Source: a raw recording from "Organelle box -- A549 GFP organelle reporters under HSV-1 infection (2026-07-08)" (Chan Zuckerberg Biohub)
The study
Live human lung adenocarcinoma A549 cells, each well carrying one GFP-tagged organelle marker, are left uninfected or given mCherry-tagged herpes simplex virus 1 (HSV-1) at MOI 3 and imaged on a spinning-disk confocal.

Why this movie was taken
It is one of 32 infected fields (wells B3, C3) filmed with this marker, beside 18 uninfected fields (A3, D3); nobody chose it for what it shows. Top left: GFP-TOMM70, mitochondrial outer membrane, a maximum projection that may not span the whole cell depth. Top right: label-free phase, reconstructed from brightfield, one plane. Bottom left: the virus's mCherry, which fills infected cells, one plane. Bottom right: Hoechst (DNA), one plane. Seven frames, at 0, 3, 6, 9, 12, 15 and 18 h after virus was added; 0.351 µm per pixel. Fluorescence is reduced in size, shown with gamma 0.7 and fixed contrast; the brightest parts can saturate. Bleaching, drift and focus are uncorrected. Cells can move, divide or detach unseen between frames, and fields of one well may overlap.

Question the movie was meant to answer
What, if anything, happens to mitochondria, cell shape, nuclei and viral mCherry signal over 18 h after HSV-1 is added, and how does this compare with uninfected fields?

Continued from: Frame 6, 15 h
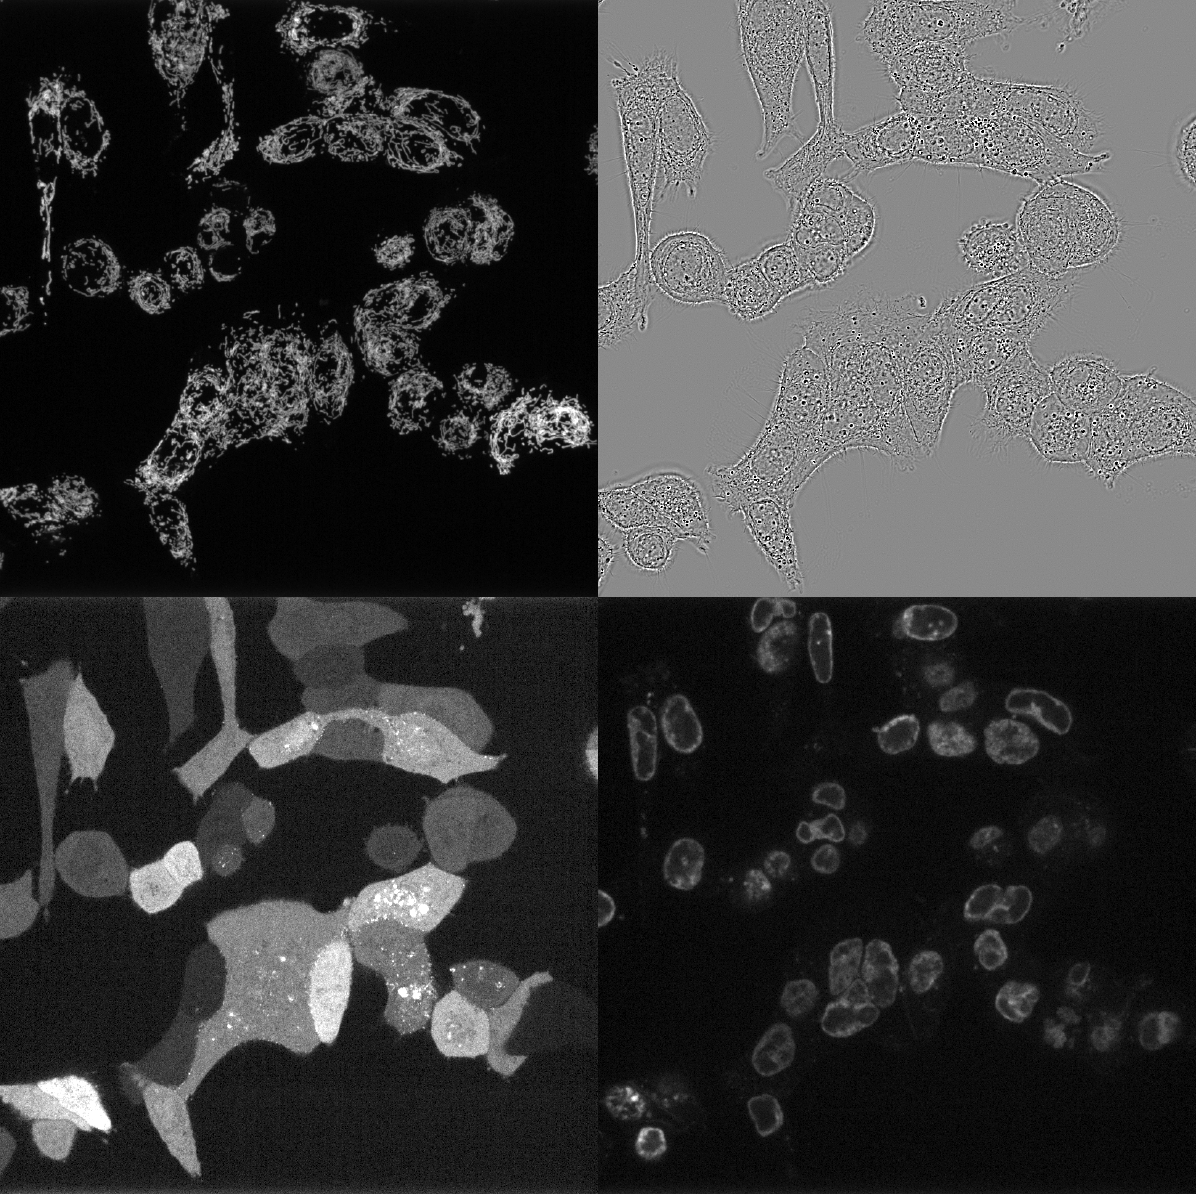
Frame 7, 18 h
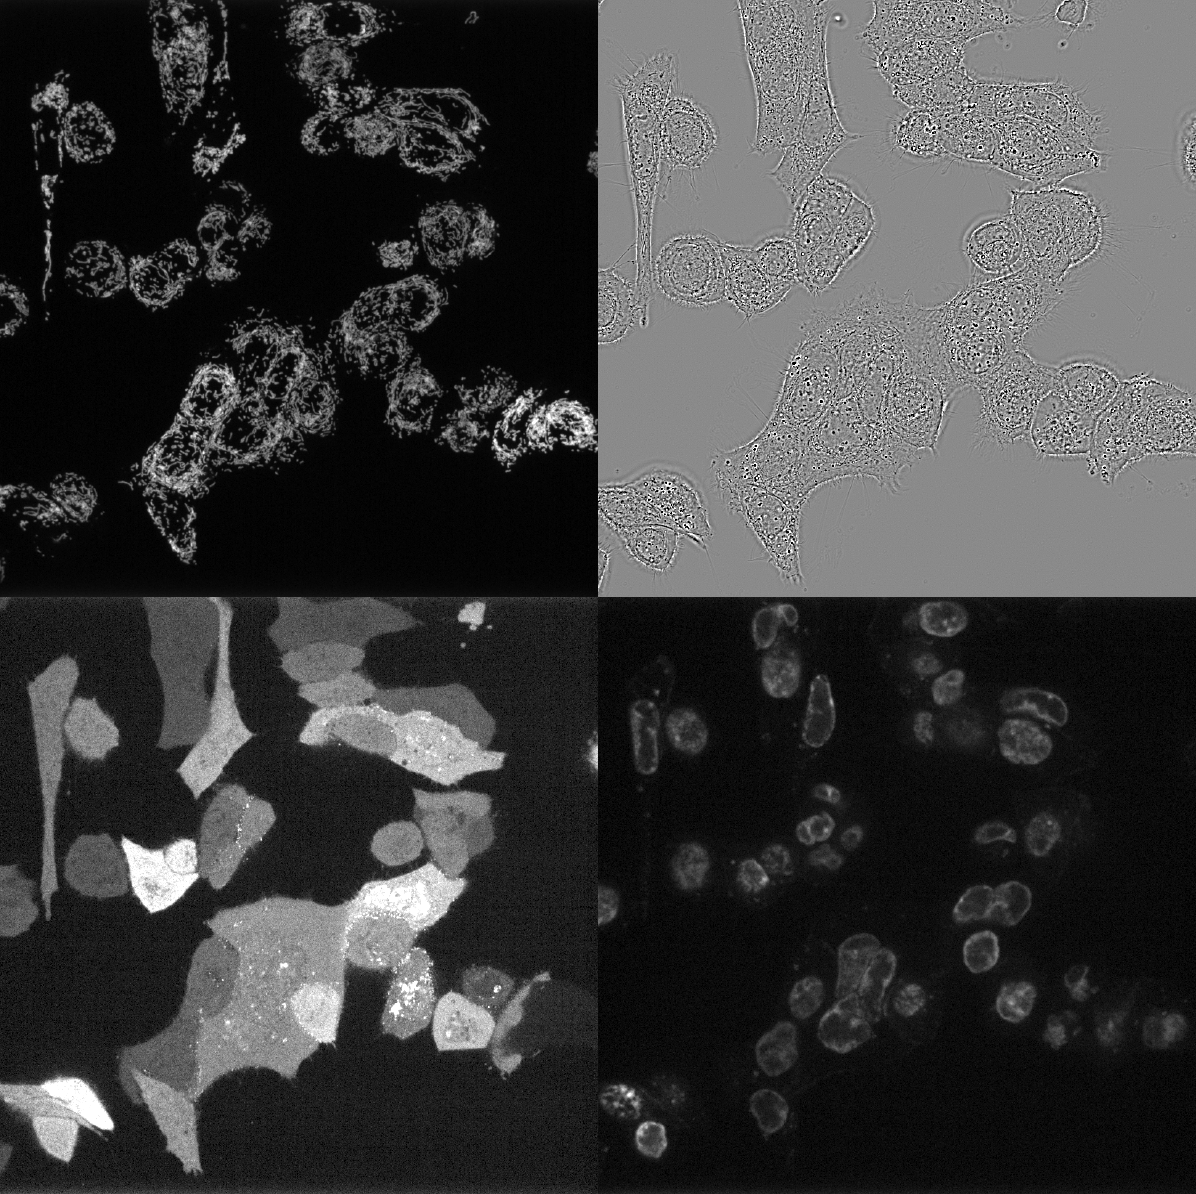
By 18 h nearly every cell is expressing viral reporter, yet most remain attached, so this is advanced infection without general lysis. The late responders beside the lower sheet and the left-hand spindle brighten further, and the compact central pair approaches saturation.

Puncta line more cell contacts, notably between two small central cells and along the sheet's edge. In other work HSV-1 progeny are delivered directly to cell junctions [PMC8704881], so viral traffic is possible, though reporter-containing vesicles are too. The upper punctate cell's large nuclear puncta become less distinct as its whole nucleus brightens.

The large rounded pair resolves into unequal regions and respreads, weakening my fusion suggestion there and showing that rounding was partly reversible. The sheet still shares mCherry around crowded, thin-rimmed nuclei, so fusion remains likely there. Some nuclei that were hollow, as in the left-hand oval, now look evenly granular, perhaps because the focal plane grazes their chromatin shell as cells round.

A late responder regains a perinuclear mitochondrial ring, while the left-hand oval holds short, dot-like mitochondria and upper-island cells keep long threads. Overall the threads have shortened, from about 3.0 free ends per 10 µm at 6 h to 4.1, as in other infected fields. Uninfected fields end near 3.9–4.0, so it is the swing from long to short, rather than the final state, that marks infection.

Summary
HSV-1 delivers its genome to the nucleus, where viral genes are expressed and DNA is replicated; mCherry reports the expression. The reporter was undetectable at 0 and 3 h, clear in two cells at 6 h, and present in over a dozen at 9 h. It then brightened and reached late responders by 15–18 h, though one cell at the lower right margin stayed very faint.

Before most cells were positive, mitochondria lengthened (3–6 h) and cells retracted: they covered 75% of the field at 3 h, 65% at 6 h and 59% from 12 h. Some cells later rounded, one large pair respread, and a cell at the top edge left a ragged fragment by 15 h. Most cells remained attached at 18 h.

From 9 h, dark nuclear interiors and thin chromatin rims spread, reaching about half of nuclei at 12–15 h, consistent with replication compartments displacing host chromatin, as known from other work [PMC5378911]. Mitochondria shortened again from 12 h, many as short pieces or perinuclear rings, while some upper-island cells kept long threads.

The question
Compared with two uninfected fields (one each from A3 and D3) and three other infected fields, most of the question can be answered. Viral mCherry rises only in infected fields. Cells retract in all four infected fields, whereas uninfected cells spread (79 to 98% and 72 to 83% of the field) and their nuclei increase from 39 to 66 and 31 to 49; here the count hardly changes (33 to 35). Hollow nuclei reach about 50% here against 0–18% in uninfected fields, but apparently fall to 27% at 18 h, where focus may mislead.

Mitochondrial free ends fall, then rise, in every infected field (here 3.7, 2.9, then 4.1 per 10 µm at 0, 6 and 18 h) but change little without virus (3.4–4.0). Perinuclear rings also occur in uninfected cells and are not a viral sign. Reporter level did not predict mitochondrial shape in single cells. TOMM70 dims by 31% here and 24–26% in uninfected fields, so most of that is shared and probably bleaching. Hoechst dims faster in infected wells, for unknown reasons. Few wells were compared, so well handling is not excluded for the 3 h changes.

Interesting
Mitochondria lengthen before the reporter appears, then shorten. Other work reports elongation in HSV-1-infected cells [PMC9262197] and fragmentation [PMC8609356]; timing might reconcile them. Confidence is moderate. Use frequent imaging from before virus addition, with mock-treated and inactivated-virus wells.

The lower sheet probably fused with a neighbour between 9 and 12 h: a nucleus in an mCherry-dark cell joined two in the sheet, its border vanished and its signal matched. This argues against division without cytokinesis. A brighter cell at the sheet's edge stayed distinct. Confidence is fairly high for this one event. Use a membrane dye, frequent imaging, mixed differently coloured cells and a virus lacking gB.

Puncta appear in only some positive cells; the largest lie inside chromatin-cleared nuclei, others outside nuclei or along contacts. The nuclear ones cannot be lysosomes; viral assembly sites or reporter aggregates are possible. Their presence is certain, their identity unknown. Stain for capsid, ICP8, gE and LAMP1, and test unfused mCherry without virus.

Three cells with very bright GFP-TOMM70 lay beside the sheet or at the margin and responded late, but TOMM70 brightness around nuclei did not correlate with mCherry at 9–15 h in four infected fields, so this is probably coincidence, despite TOM70's role in MAVS–IRF3 signalling [PMC7583919].

